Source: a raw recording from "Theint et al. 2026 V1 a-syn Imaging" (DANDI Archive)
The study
Lewy body dementias involve alpha-synuclein aggregates in cortical neurons and impaired visual perception. The authors inject primary visual cortex (V1) of Thy1-jRGECO1a mice with alpha-synuclein pre-formed fibrils, which seed aggregates, or a control solution, and image the awake mice through a cranial window over the following months.

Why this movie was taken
It is one of many recordings of spontaneous and visually evoked activity; nobody chose it for what it shows. It shows upper-layer V1 of an awake, head-fixed mouse 2 months after injection; the file does not say which injection. jRGECO1a is a red calcium indicator that brightens when neurons and their processes fire; it does not report aggregates. By protocol, gratings drifting in one of 8 directions were shown to the opposite eye for 1 s, with 3 s of gray between; onset times and directions are not in the file. Left: fluorescence, fixed contrast. Right: dF/F against each pixel's 30th percentile in this clip, black 0% to white +91%; faint flickering grain is photon noise. The 59.6 s excerpt has 150 frames, each averaging 4 raw frames taken at 10 Hz (0.4 s per frame). Pixels 1.1 µm. Frames were rigidly aligned; motion in depth and bleaching remain uncorrected. The view may be rotated or mirrored.

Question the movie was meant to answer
How does cortical alpha-synuclein pathology affect, if at all, the activity of V1 neurons during visual stimulation?

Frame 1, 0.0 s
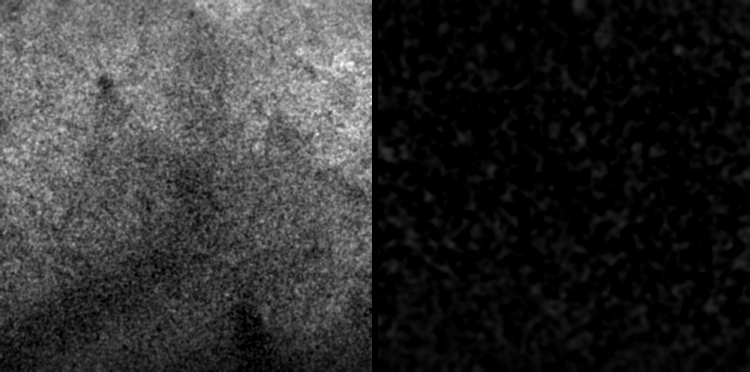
Excitatory pyramidal neurons in upper-layer V1 carry jRGECO1a, a calcium sensor that brightens when spikes open voltage-gated calcium channels in somata and dendrites, and when synaptic input lets calcium into spines. In mouse V1 generally, neurons tuned to a grating's direction fire together during the stimulus, while locomotion and arousal raise or reshape activity across the network. Seeded alpha-synuclein could disturb this by impairing presynaptic release or by shifting the balance of excitation and inhibition. The recording tests whether firing changes, but the injection is not identified, so nothing here can be assigned to pathology.

At this moment the network is quiet. The dF/F panel stays near zero, with only photon-noise grain and no cell body or dendrite standing clearly above it. The resting fluorescence is a diffuse haze, probably neuropil (intermingled dendrites and axons, with some out-of-focus light), and few somata can be told apart. Its broad dim zones are probably shadows of overlying surface vessels, and the small dark spot may be a vessel plunging through the plane; signals beneath these shadows will be harder to detect. Low calcium fits a gray-screen interval, but weakly driven or sparse firing would look the same.

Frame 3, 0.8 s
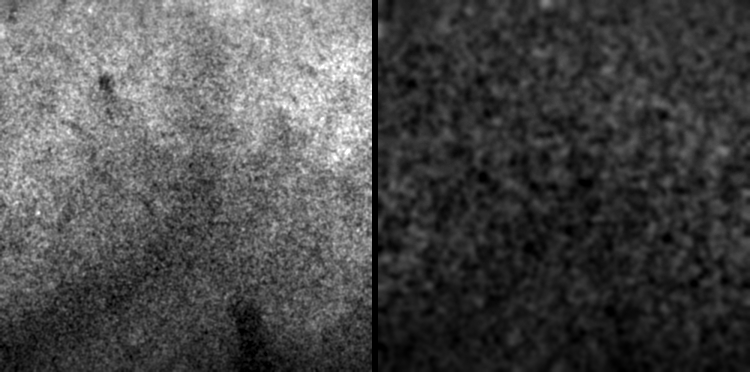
Neuropil across this patch of V1 probably becomes active together. dF/F stays near zero through 0.4 s, then rises within one 0.4 s frame to roughly 10–20% almost everywhere, and raw jRGECO1a fluorescence brightens too. No soma or dendrite stands out, so the rise is spread through the haze of fine processes. Many dendrites and axons each gaining a little calcium, from backpropagating spikes, presynaptic calcium entry and synaptic input to spines, would give this pattern.

A grating onset could recruit these processes through thalamic and local inputs. An arousal or locomotion surge acting through neuromodulators could do the same, and without stimulus times the two cannot be separated. Fluorescence gains about four times more in the brightest tissue than in the darkest vessel shadows, whereas stray screen light would add a similar amount everywhere, so most of the rise comes from the labelled tissue. A shift in depth as the mouse moves remains possible, because it too can brighten the whole field at once.

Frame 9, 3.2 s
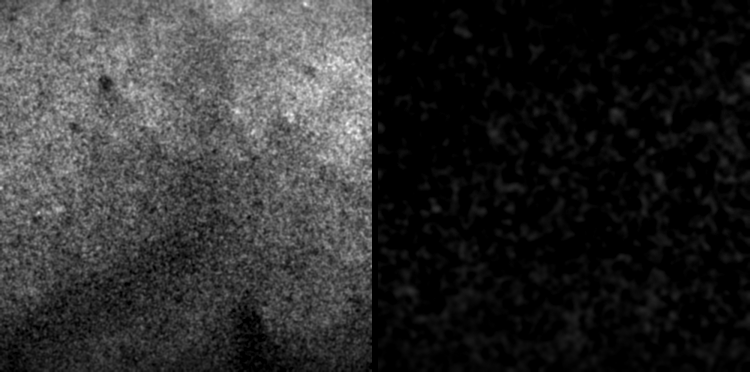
The neuropil's shared activity ends and calcium drains away in steps. jRGECO1a dF/F falls from about 16% at 0.8 s to 10% at 1.2 s, holds there through 1.6 s, drops to about 6% at 2.0 s and is near baseline by 2.8 s. Pumps and exchangers clear calcium after firing. In V1 of Thy1-jRGECO1a mice the somatic signal halves in only about 0.11–0.18 s once a visual response ends [PMC6181368], so a plateau to 1.6 s probably means that the neurons kept firing until then, at a lower rate than at first.

A strong start followed by a weaker second would suit adaptation during a 1 s grating, and a short arousal surge would look similar. A slow drift in depth could also mimic the decline.

One small focus in the brighter tissue stays above its surroundings from 0.8 to 1.6 s and has largely faded by 2.0 s, probably a dendrite or small part of a cell more active than its neighbours. Other spots last about a frame and are too brief to assign. No clear soma emerges, so the event stays mainly a population signal.

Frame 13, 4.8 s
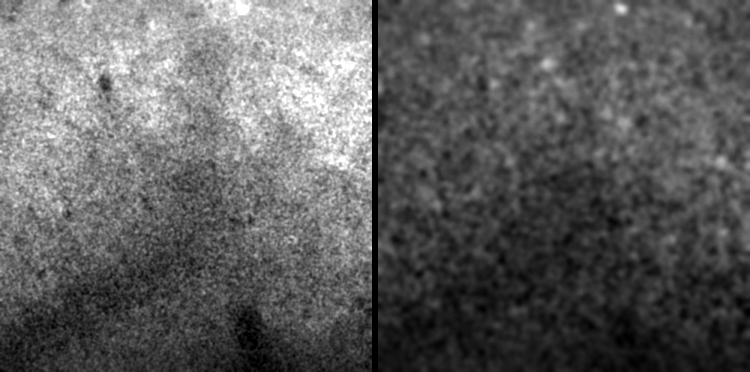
The neuropil becomes active together again, more strongly than in the first event. After staying near baseline through 4.0 s, jRGECO1a dF/F rises to roughly 10% at 4.4 s and about 30% in the brighter tissue at 4.8 s. The measured gain is smaller under the vessel shadows, but the signal there is too dim for that difference to show weaker activity. Calcium is probably still building as recurrent and incoming synaptic drive recruit more dendrites and axons.

The two rises begin about 3.6–4 s apart, close to the 4 s grating cycle, which makes visual drive more plausible than before. Two events cannot establish a rhythm, and a different direction or added arousal could explain the larger response.

Several compact foci now exceed the haze, including one at the field edge that is also bright in raw fluorescence. These are probably strongly active dendrites or somata, but most appear only in this last frame.

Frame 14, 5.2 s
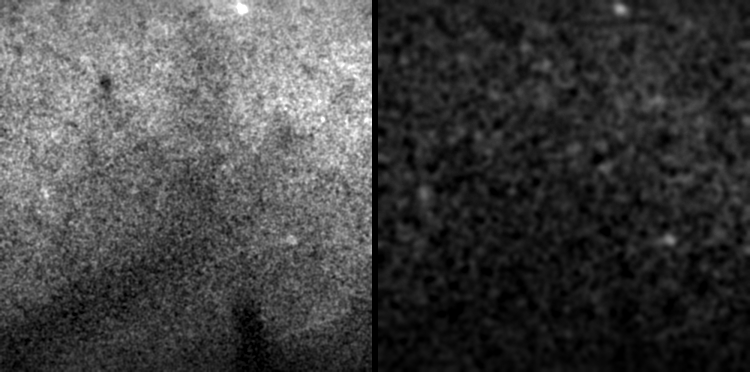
The neuropil loses more than half of its shared signal within one 0.4 s frame, probably because many neurons stop firing together. jRGECO1a dF/F in the brighter tissue drops from about 31% to 14%, and raw fluorescence dims too. The sensor can follow such a drop: in V1 of Thy1-jRGECO1a mice its signal halves in about 0.11–0.18 s [PMC6181368]. The first event lasted longer, so there the firing itself probably lasted longer. The fine texture of vessels and tissue is about as similar between the two frames as between other neighbouring frames. A small movement in depth is therefore possible but not needed to explain the loss.

A few foci do not fall with the haze. The one at the field edge stays bright, and two others, each about soma-sized or smaller, now stand out in both raw fluorescence and dF/F. One of them was already raised at 4.8 s and has about doubled in place, which suits a neuron or dendrite still firing. Whether they fade as calcium transients do should help decide.

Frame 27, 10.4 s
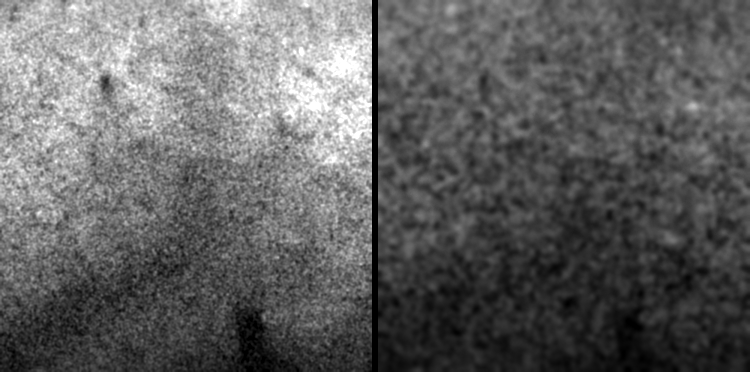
The neuropil quiets in an unsteady way, then becomes active together twice in quick succession. jRGECO1a dF/F rebounds briefly to about 20% at 5.6 s and 15% at 6.4 s, stays low from 6.8 to 8.0 s, rises from 8.4 s to near 29% in the brighter tissue at 8.8 s, drains to about 5% by 10.0 s and jumps back to roughly 32% at 10.4 s. The rise to 8.8 s comes 4 s after the one to 4.8 s, which strengthens the case for grating drive. The decline from 8.8 s is graded over about 1.2 s, as a calcium response to a 1 s stimulus would be.

The rise at 10.4 s comes too soon for the next grating. An offset response, or an arousal or running surge acting on the same network, could explain it. Depth motion could contribute, though nothing in the tissue's fine texture marks these frames out.

The newest focus seen at 5.2 s fades over about 0.8 s, as a calcium transient would. Others then stand out: one next to the plunging vessel at 6.0 s, and one beside the central vessel shadow at 6.4 and 6.8 s. Different dendrites or small cell parts probably fire briefly in turn, though passage through the plane could look similar.

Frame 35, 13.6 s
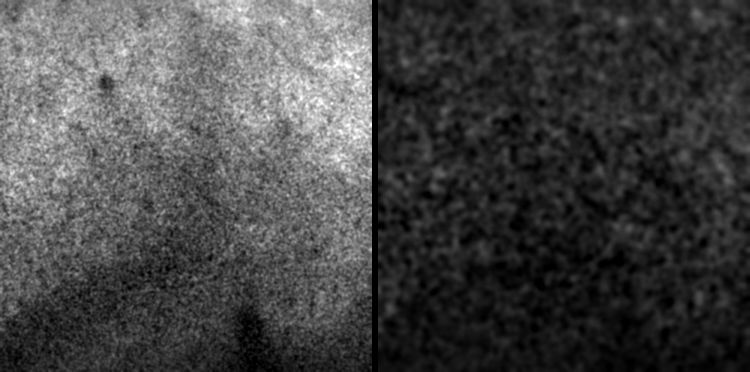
The neuropil stays active for more than two seconds before settling only partly toward quiet. jRGECO1a dF/F in the brighter tissue drops from about 32% to 17% between 10.4 and 10.8 s, is back near 27% at 11.6 s, stays at 21–24% through 12.8 s and falls to about 15% by 13.6 s. The first drop is within the sensor's speed in these mice, so network firing probably fell and then resumed. Sustained elevation outlasting any one grating suits a change in arousal or running, though drift in depth could contribute.

A grating-locked response was due near 12.8 s, but no separate step rises above the elevated signal. That neither supports nor excludes visual drive: a response could be hidden on top of ongoing activity, or the direction could be poorly matched.

One compact focus beside the plunging vessel appears at 10.8 s and fades in place over about a second. Another at the field edge does the same from 11.6 s, and two close together light up at 12.8 s. Abrupt onset with slower decay in one place suits calcium transients in dendrites or small cell bodies better than a sweep of focus.

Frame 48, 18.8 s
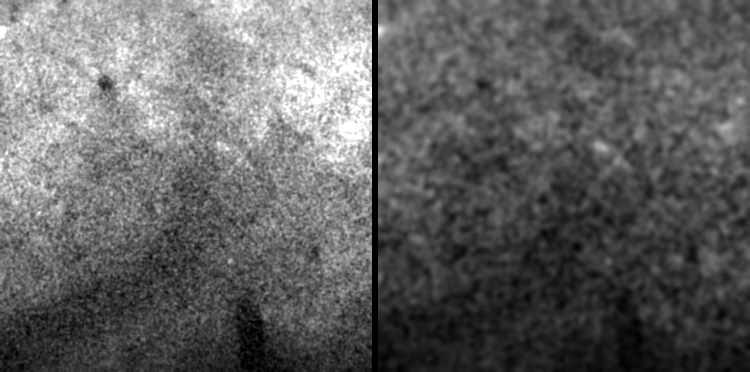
The neuropil falls quiet, then becomes active together twice. jRGECO1a dF/F drains from about 20% at 14.0 s to near zero by 14.8 s as calcium is cleared, stays low through 16.0 s, then jumps to 26% in the brighter tissue at 16.4 s and 27% at 16.8 s. It eases to about 14% by 17.6 s and climbs again to about 34% at 18.8 s.

The 16.4–16.8 s event falls two 4 s cycles after the rise at 8.8 s, and its graded decline resembles earlier responses, so the visual account regains support. The larger rise to 18.8 s comes too soon for another grating. It resembles the pair at 8.8 and 10.4 s, so an offset response or an arousal surge is possible.

Several foci light up at 16.4–16.8 s. One at the field edge stays above its surroundings until about 18.4 s, and another in the bright tissue fades over about a second, probably dendrites or cell bodies clearing their own calcium. At 18.8 s a different one brightens with a fine, forked extension, probably a branching dendrite.

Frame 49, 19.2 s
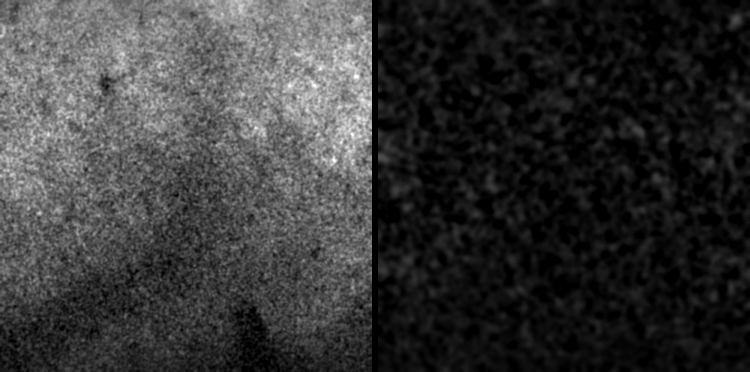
The neuropil loses nearly all of its shared signal in one 0.4 s frame, as if network firing stopped almost at once. jRGECO1a dF/F in the brighter tissue drops from about 34% to 4%, and raw fluorescence dims across the field. That needs a decay constant near 0.2 s. In V1 of Thy1-jRGECO1a mice the signal halves in about 0.11–0.18 s [PMC6181368], equivalent to a constant of roughly 0.16–0.26 s, so the sensor can just keep up if firing had already ended during the frame before. The first event drained more slowly, probably because its drive faded more gradually.

Movement in depth could exaggerate the loss, but the tissue's fine texture remains about as similar as between other neighbouring frames, so it gives no clear evidence of movement. A synchronous end to firing, for example as inhibition cuts off an arousal burst, is an equally good guess.

The forked dendrite dims in the same frame but keeps a faint excess over its surroundings, as a draining calcium transient would. One frame cannot settle whether it is emptying of calcium or leaving focus.

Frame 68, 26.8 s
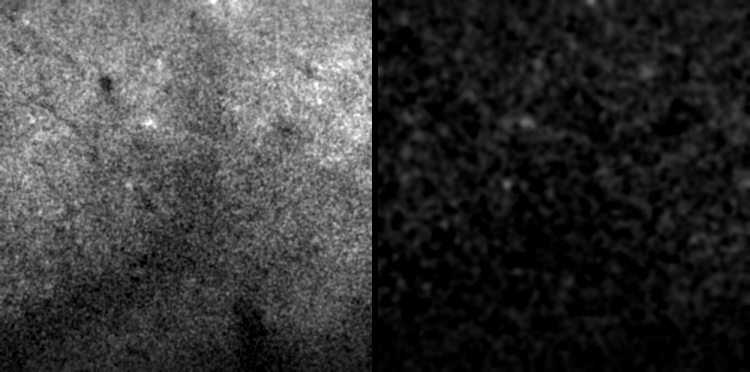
The neuropil rebounds once, sinks to its quietest state so far, then recovers weakly. jRGECO1a dF/F returns to about 16–20% for a single frame at 19.6 s, proportionally most in the dim zones under the vessels, and is gone again at 20.0 s. It lies at or below baseline from 22.0 to 24.4 s, then alternates within about 8% of baseline to 26.8 s. Small rises of about 11 points at 20.8 s and 14 points at 24.8 s fall where a 4 s cycle after 16.8 s predicts them, so gratings probably still drive the tissue, only more weakly. Lower arousal could reduce shared drive, and a slow change in focus could deepen the trough.

Some small structures act independently. One near the field edge stays roughly 25% above its surroundings from 23.2 to 24.8 s while the haze around it goes dark. A second, on the edge side of the plunging vessel, lights up at 24.0 s and again at 24.8–25.2 s. The forked dendrite reappears in place at 19.6 s, and a focus near the plunging vessel brightens at 25.2 s and again at 26.8 s. Repeated signals at fixed places are more easily explained by neurons or dendrites firing than by random movement through the plane.

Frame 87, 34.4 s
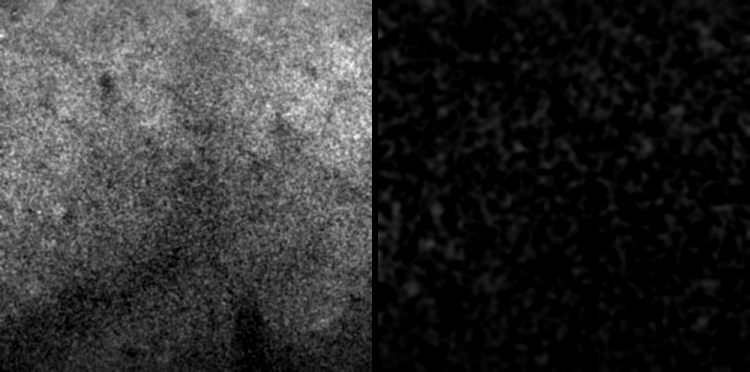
The neuropil alternates between quiet and shared activity, and two of its rises keep the 4 s grating cycle. jRGECO1a dF/F is near baseline through 28.0 s, holds at about 10% from 28.4 to 29.6 s, and is nearly gone by 30.4 s. After brief single-frame rises at 30.8 s (about 12%) and 31.6 s (about 20%), it climbs to about 20% at 32.8–33.2 s and drains to zero by 34.4 s. The plateau at 28.4–29.6 s lasts about as long as a 1 s grating, and the rise at 32.8 s follows its middle by 4 s, which strengthens the case for visual drive. The two extra rises fit no grating onset and probably reflect spontaneous or arousal-linked firing, or movement.

A larger patch, roughly soma-sized, lights up at 32.0 s, is brightest at 32.4 s while the haze around it has faded, and declines in place until about 33.6 s. It is probably a soma or several neighbouring dendrites with its own calcium transient. At 29.6 s four foci light up together although the haze stays level, most for only a frame. The one near the plunging vessel was already raised at 28.4–28.8 s and remains so to 30.4 s, so it is probably a recurrently active structure.

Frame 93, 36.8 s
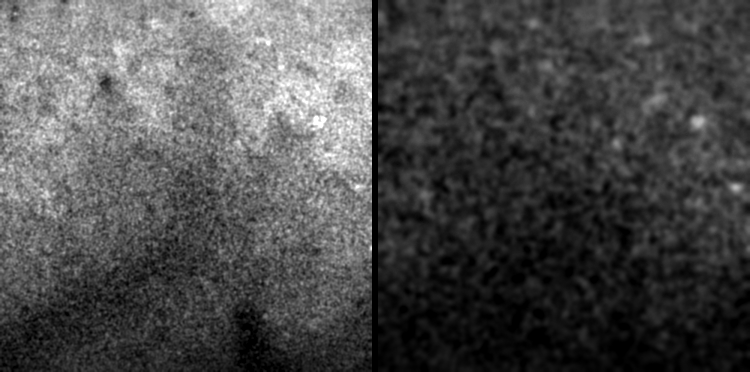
The neuropil stays quiet for about a second and a half, then becomes active together on schedule. jRGECO1a dF/F is at or below zero at 34.8, 35.2 and 36.0 s, apart from a slight one-frame lift at 35.6 s, then reaches nearly 10% at 36.4 s and about 20% in the brighter tissue at 36.8 s. This follows the 32.8 s rise by 4 s, so visual drive gains support. The gain is weaker around the vessel shadows than in earlier events, so focus, blood absorbing light, or uneven firing may shape it too.

One focus in the bright tissue near the field edge is strong at 35.6 s and weaker in the same place at 36.0 s, although its surroundings have gone dark, probably a dendrite or small cell with its own calcium transient. Other foci appear at neighbouring positions at 36.0, 36.4 and 36.8 s. Several dendrites or cells may be firing in turn, or motion may be carrying the plane through a cluster of them.

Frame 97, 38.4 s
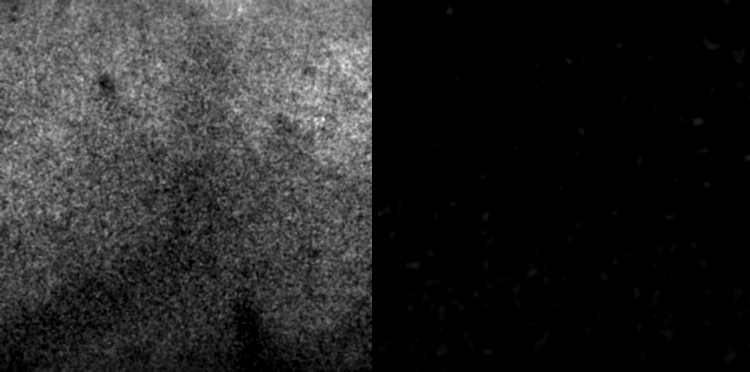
One roughly soma-sized structure in the bright tissue near the field edge, probably a neuron's cell body or a thick dendrite, gives a convincing local calcium transient. Its excess over the surrounding haze grows from 36.8 s through 37.2 s to about 35% at 37.6 and 38.0 s, although the haze itself peaks at 37.2 s and roughly halves by 37.6 s. It therefore keeps firing, or clears calcium later, than its neighbours, in one fixed place.

By 38.4 s the neuropil has dropped to or below baseline across the field. The structure loses most of its signal then too, but still stands about 14% above the tissue around it, with a dim centre like an unlabelled nucleus. Falling to baseline within one frame is possible for this fast sensor if firing stops; a dip below baseline suggests that drift in depth or more light absorbed by blood may add to it. The preceding rise and decline fit a grating response, but arousal could produce them too.

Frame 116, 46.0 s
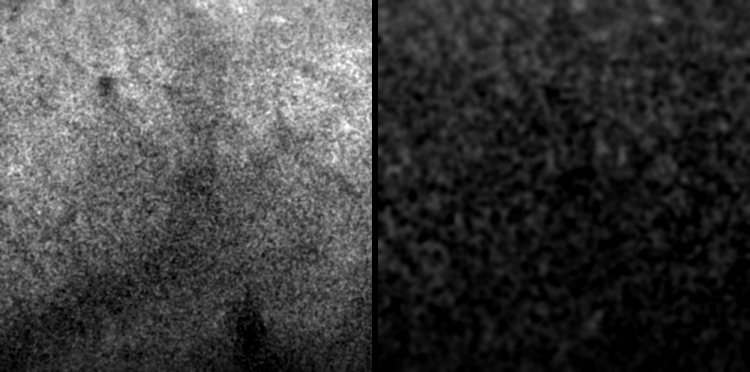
Shared neuropil activity returns twice on the 4 s grating cycle, more weakly than before, with smaller flickers between. From well below baseline at 38.8 s, jRGECO1a dF/F recovers to about 5% by 40.4 s, reaches 10–13% at 40.8 s and falls to about 1% at 41.6 s. It is near zero at 43.6–44.0 s and back to about 7% at 44.8 s. High points at about 36.8, 40.8 and 44.8 s strengthen the case for visual drive, and arousal could still set their size. Brief rises at 39.2, 42.0, 43.2 and 46.0 s fit no grating onset, so spontaneous firing or small movements also contribute.

The rise at 46.0 s follows a dip at 45.2 s, so it is a new event rather than prolonged firing. It is stronger in the bright tissue than around the vessel shadows, as the signal has mostly been since about 37 s, which suits a slow optical or vascular change.

Two compact foci beside the central shadow stand out at 42.4 s and are gone by 43.6 s; one lies where the forked dendrite was bright at 18.8 s. Another at the field edge stays lit from 44.8 to about 46.0 s. They are probably dendrites or cells with their own calcium transients. Short, paired structures appear near the central shadow at 46.0 s.

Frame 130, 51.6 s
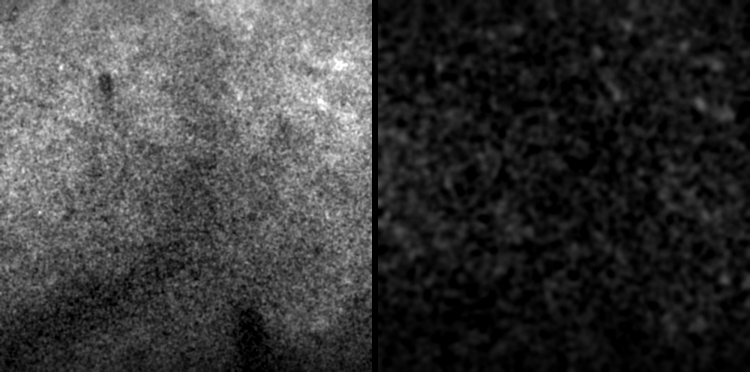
The neuropil gives another rise on the 4 s grating cycle. jRGECO1a dF/F stays within about 8% of baseline from 46.4 to 48.4 s, reaches 10–13% at 48.8 s, one cycle after 44.8 s, drops to about 1% at 49.2 s and returns to about 11% at 49.6 s. This adds support for visual drive, but arousal or movement locked to the stimulus would keep the same rhythm. By 50.8 s the signal is below baseline nearly everywhere, and at 51.2 s it jumps to about 12–15%, too early for the next grating, then halves by 51.6 s. Such brief swings probably mix spontaneous network firing with small movements.

Single structures fire while the haze is quiet. One in the tissue away from the central shadow lights up at 47.6 s, almost 50% above its surroundings while these are at or below baseline, and fades in place over about a second, a clear private calcium transient in a small soma or dendrite. Beside the central shadow, where the forked dendrite was bright at 18.8 s, a structure peaks at 46.4 s, fades by 47.2 s and peaks again at 48.0 s, before the shared rise. Its repeated signal in one place argues for activity. At 51.2–51.6 s different foci and a short process near the field edge stand out, either active or newly in focus.

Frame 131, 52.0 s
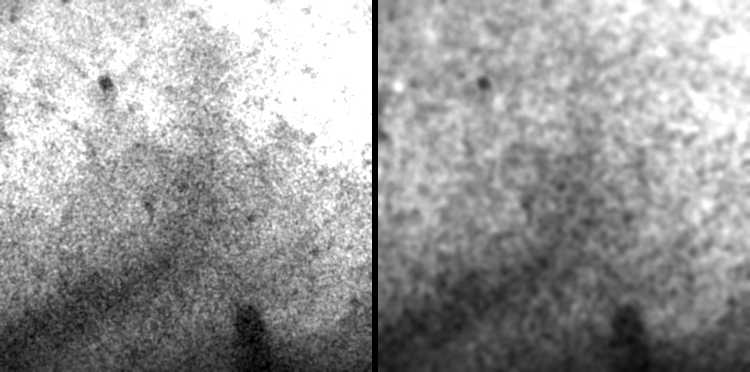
The neuropil brightens far more than at any earlier moment, most simply explained by a surge of firing shared by the whole patch. Within one 0.4 s frame jRGECO1a dF/F goes from near 6% to roughly 50–70% in the brighter tissue, and raw fluorescence saturates in part of it, against about 30–35% at the earlier peaks. The fine vessels and tissue texture that can still be compared match those just before about as well as ordinary frames match each other, so the plane has not obviously moved to different structures. A small movement in depth could still add to the signal, and a change in excitation or light collection would brighten everything alike.

Calcium entry through synchronous spikes can rise this fast. A startle or running bout could drive it through arousal, and an abnormally synchronous, epileptiform-like discharge is another possibility: in some other calcium-sensor mouse lines such events appear as large, brief flashes in the mean two-photon signal [PMC5604087]. The rise starts slightly before a grating response was due and its size matches no earlier cycle, so vision alone is a poor explanation. Fluorescence gains most where labelling is bright, which argues against stray light.

Decay at the sensor's own speed would support calcium.

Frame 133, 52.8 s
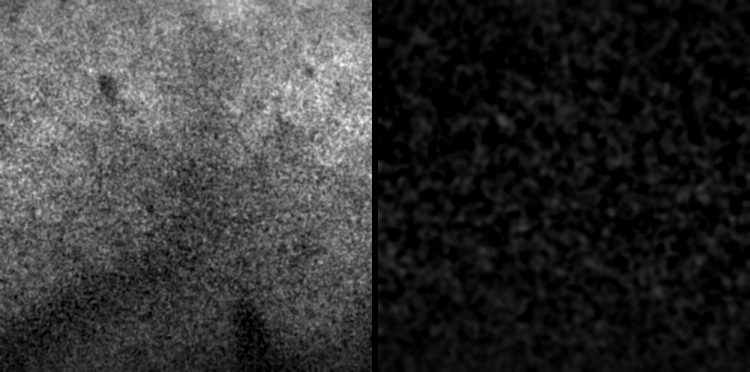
The neuropil's huge signal ends almost completely between two 0.4 s frames. jRGECO1a dF/F stays near 60–70% in the brighter tissue at 52.4 s, then sits within a few percent of baseline everywhere at 52.8 s. The plateau across two frames suggests a burst lasting roughly 0.8 s. Synchronous firing that stops abruptly, as when strong inhibition or depolarisation block ends a network burst, could give much of this loss, because jRGECO1a is fast in these mice.

The drop is at the limit of the sensor, however. Even with the shortest half-decay reported for a Thy1-jRGECO1a line, about 0.11 s in V1 [PMC6181368], some 8% of the signal would remain after 0.4 s, and only about 5% does. Something probably darkens the tissue as well, such as a shift in depth or more light absorbed by blood. A purely mechanical or optical jolt therefore cannot be excluded, although the fine texture during the bright frames matches the tissue just before.

No grating response stands out at 52.8 s, one cycle after 48.8 s, but the collapse would mask one.

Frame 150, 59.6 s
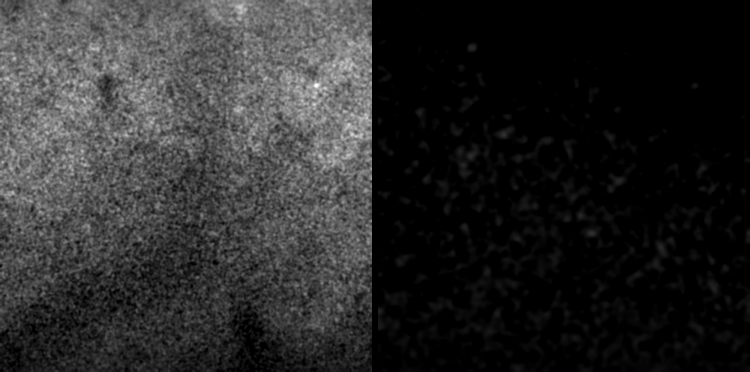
The neuropil sinks below its usual baseline after the large event, then shows one modest shared rise. jRGECO1a fluorescence reaches about 16% below baseline at 54.0 s (19% in the normally brighter tissue), recovers to about 5% below by 55.6 s, slips back, rises about 11 points to roughly 2% above baseline at 56.8–57.2 s, and is again about 13% below at 58.4 s. The rise at 56.8 s is two 4 s cycles after 48.8 s, so a visual response is plausible.

Reduced firing after a strong burst would fit the timing of the trough. Bleaching alone would not recover within seconds. Vessel dilation could absorb light, but in GFP-labelled V1 the average fluorescence change at running onset was only about 1% [PMC12119086], so slow drift in depth is a likelier optical contribution, and the brighter tissue stays the most affected.

Neurons still fire singly. On the edge side of the plunging vessel, where a focus lit up at 24.0–25.2 s, a ring with a dark centre brightens from 56.8 s, is strongest at 57.6 s as the haze is already fading, and is nearly gone by 58.0–58.4 s. This is probably a soma with its nucleus free of sensor. Another focus at 57.2 s fades over about 0.8 s, and one beside the vessel shadow at the field edge holds its place from 54.8 to 56.4 s.

